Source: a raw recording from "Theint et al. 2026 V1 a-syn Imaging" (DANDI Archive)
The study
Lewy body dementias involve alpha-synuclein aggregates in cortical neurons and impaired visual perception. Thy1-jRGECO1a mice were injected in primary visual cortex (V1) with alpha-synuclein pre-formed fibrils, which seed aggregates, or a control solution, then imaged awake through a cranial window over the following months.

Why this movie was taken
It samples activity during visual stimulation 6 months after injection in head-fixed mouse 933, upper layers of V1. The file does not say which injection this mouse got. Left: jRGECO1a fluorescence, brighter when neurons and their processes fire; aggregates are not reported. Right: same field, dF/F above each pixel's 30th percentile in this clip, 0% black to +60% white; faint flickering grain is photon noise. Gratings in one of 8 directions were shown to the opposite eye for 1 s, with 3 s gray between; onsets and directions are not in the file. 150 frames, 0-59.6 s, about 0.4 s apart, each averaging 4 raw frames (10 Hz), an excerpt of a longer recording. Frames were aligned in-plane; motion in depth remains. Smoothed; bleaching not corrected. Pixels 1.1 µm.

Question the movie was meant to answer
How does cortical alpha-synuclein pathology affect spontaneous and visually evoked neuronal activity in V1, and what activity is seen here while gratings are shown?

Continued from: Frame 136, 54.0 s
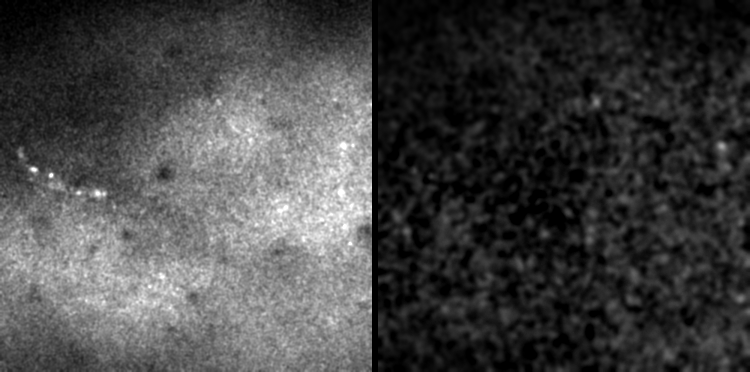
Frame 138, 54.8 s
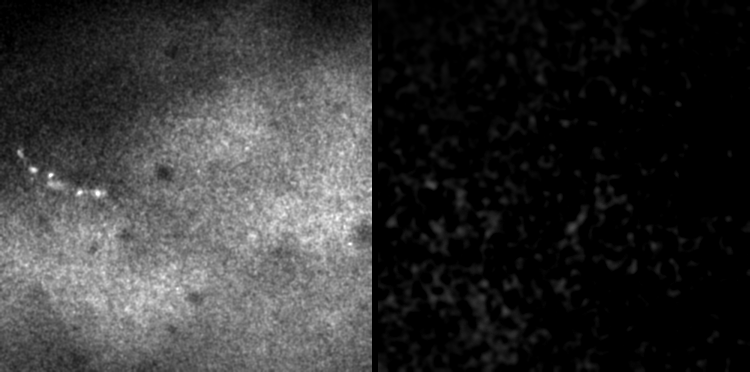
The neuropil's broad calcium rise ends, with the network falling nearly silent within 0.8 s. By 54.4 s the signal has thinned and the upper left, dim region included, has dropped first, while the lower right stays weakly active. By 54.8 s the right is silent and only faint patches remain in the lower left and centre. Counted from 53.6 s, the episode lasts about 1 s, which one grating response or a short arousal-linked bout could produce.

This loss comes 4 s after the one at 50.8 s, continuing the run of falls at 34.8, 38.8, 42.8, 46.8 and 50.8 s. The repetition on the grating period makes a stimulus-linked component likely, whether a visual response or a movement or arousal reaction to each grating. The right sinks about 5% below baseline, within the range of earlier troughs, and jRGECO1a decays fast enough for the fall to follow firing. Fine points on the right fade and the pale body among the puncta becomes clearer, so a small focus change may add to it.

The far-right point is gone by 54.4 s. A faint arc around a diffuse patch in the lower right then lasts one sample, too weak to call a soma.

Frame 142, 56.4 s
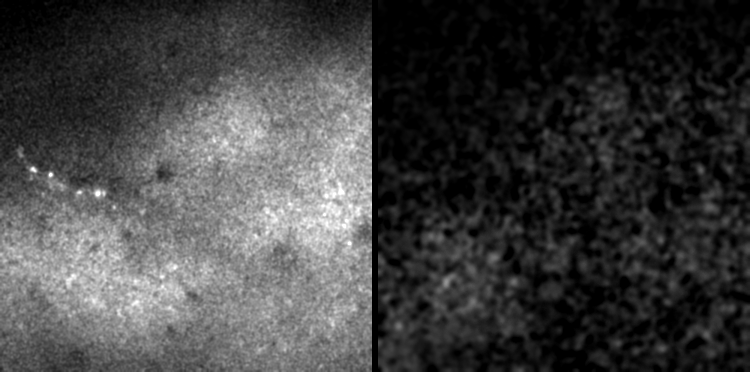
The neuropil stays near silence at 55.2 s, then regains calcium signal across most of the network. Weak activity returns through the centre at 55.6 s, spreads across the lower neuropil at 56.0 s, and by 56.4 s is strongest in the lower left, about 11% above baseline, while reaching the right and upper centre. This is probably summed weak firing in many dendrites and axons. The last four rises began near 49.2, 52.4, 53.6 and 55.6 s, too close together for all to be grating-onset responses on a 4 s cycle. Some must be offset-related or spontaneous, or come from arousal, movement or focus, even though the broad peaks at 50.0 and 54.0 s fit the cycle.

The dim region stays near baseline, so this rise is not a uniform brightening. A fine line and sharper points appear in the lower neuropil, so refocusing may add to it, or thin processes may be firing.

A point just below the puncta matches a raw punctum at 55.6 s and fades by 56.4 s, perhaps a bouton or dendrite firing or crossing focus. A small round patch in the lower centre at 56.4 s could be a soma but is too faint to count.

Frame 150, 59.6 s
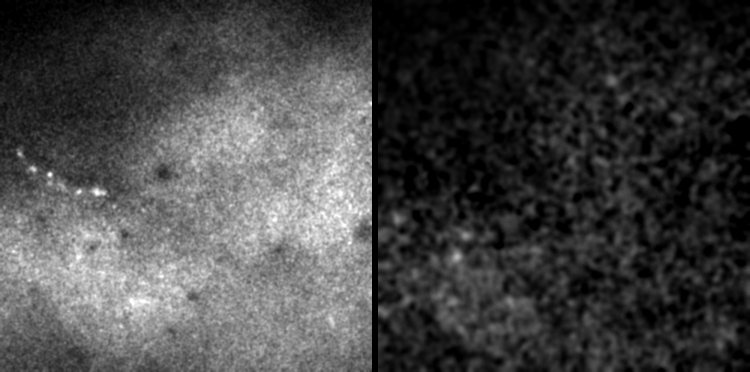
The neuropil loses its calcium rise by 56.8 s, then weak activity moves between the two sides before a broad rise ends the clip. A faint haze returns at 57.2-57.6 s, with the dim region rising most in proportion, and shifts to the right and lower right at 58.0 s. At 58.4 s the lower right alone keeps a clear signal. By 59.2 s the lower left is active while the right is silent, and at 59.6 s most of the network joins, strongest in the lower left at about 13%.

Different groups of weakly firing dendrites and axons could alternate like this. A left-right seesaw within 0.8 s is also what tilt through focus would produce, although side-to-side differences over the clip do not follow changes in fine structure. Two points below the puncta at 59.6 s lie beside a dark spot that sharpens then, so they may be firing boutons or tissue entering focus. The round patch at 56.4 s does not persist, so it gives no support for a soma.

Over the minute, no soma clearly fires. Part of the weak haze repeats on the 4 s grating cycle, with many broad peaks and sharp falls 4 s apart, but the rest does not, and nothing here can be tied to alpha-synuclein pathology.

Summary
The upper-layer neuropil of V1 stays weakly active throughout this minute, with no cell body clearly firing. When Thy1-jRGECO1a neurons fire, calcium enters their dendrites and axons and the indicator brightens. Thousands of unresolved processes add up to a haze that gratings, arousal or locomotion can lift.

The haze swings between about 10% below and 12% above baseline. Early rises (about 2-6 s and 9-12.4 s) last 3-4 s, and a brief field-wide volley follows at 14.4-14.8 s. From about 22 s many rises are short, with broad peaks near 22.0, 26.0, 30.0, 34.0, 38.4, 46.0, 50.0 and 54.0 s and sharp falls at 22.8, 26.8, 34.8, 38.8, 42.8, 46.8, 50.8 and 54.8 s, the deepest leading to silences at 27.2 and 42.8 s. Other rises, as at 35.6, 43.6, 52.4 and 56.4 s, fall between them. A final rise, strongest in the lower left, is still present at 59.6 s. Isolated points brighten briefly, perhaps boutons or dendrites, and a soma-sized diffuse patch brightens once, at 4.8-5.6 s.

The bright puncta do not change with the haze, so it is not a change in illumination. jRGECO1a's half-decay of 110-180 ms in V1 somata (PMC6181368) allows the sharp falls to follow firing. Depth motion may shape some of them, for example at 2.4, 47.6 and 50.8 s, but fine structure does not generally change with the haze. The signal recovers each time, so bleaching does not dominate.

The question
This movie does not answer how alpha-synuclein pathology affects activity. The injection is unknown, aggregates are not reported, and no treatment groups can be compared.

It answers partly what activity occurs during gratings. About 18% of the haze's variance repeats on the 4 s grating cycle, more than expected from irregular fluctuation, with a swing of about 6% from peak to trough. The same measure gives 50% and 28% in two other mice viewing gratings, and no significant cycle in this mouse in front of a black screen at the same age. A stimulus-linked component is therefore likely, as expected from reliable neuropil responses to gratings in V1 (PMC5519560), but weaker than in those mice. It could be a visual response or an arousal or movement reaction to each grating; without onset times its latency and tuning are unknown. Most of the fluctuation is not locked, and the black-screen clip also has rises and abrupt falls, so much of it is probably spontaneous. The lack of firing somata is not evidence of pathology, because the plane seems shallow and shows few somata.

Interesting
First, the row of bright puncta along the dim region's border persists all minute and does not follow the haze. It may be autofluorescent material, such as lipofuscin, in perivascular or meningeal cells, or jRGECO1a stored in neuronal lysosomes (PMC4846379). I am moderately confident it does not report firing, but unsure of its identity. Spectral imaging, a vessel dye, and macrophage and lysosome staining would test this.

Second, the haze alternates between left and right neuropil, as at 58.4-59.2 s. Different groups of processes could be active in turn, or tissue could tilt through focus; side-to-side differences do not follow changes in fine structure, which gives tilt little support overall, so I leave both open. Fast volumetric imaging with a calcium-insensitive reference fluorophore, alongside running and pupil records, would separate them.

Third, some isolated points return at the same site: one near the upper central border at 26.0-26.4, 35.6, 37.2 and 53.6-54.0 s, and another below the puncta at 2.4-4.0, 9.6, 36.0 and 38.0-38.4 s. Others outlast the haze, as on the right at 22.8 s, or brighten when it is low, as at 39.6 s. They could be boutons or dendrites firing repeatedly; my confidence is moderate at best, since crossing focus looks alike. Faster, higher-magnification imaging aligned to grating times, with a structural label, would show whether they are stable and tuned.

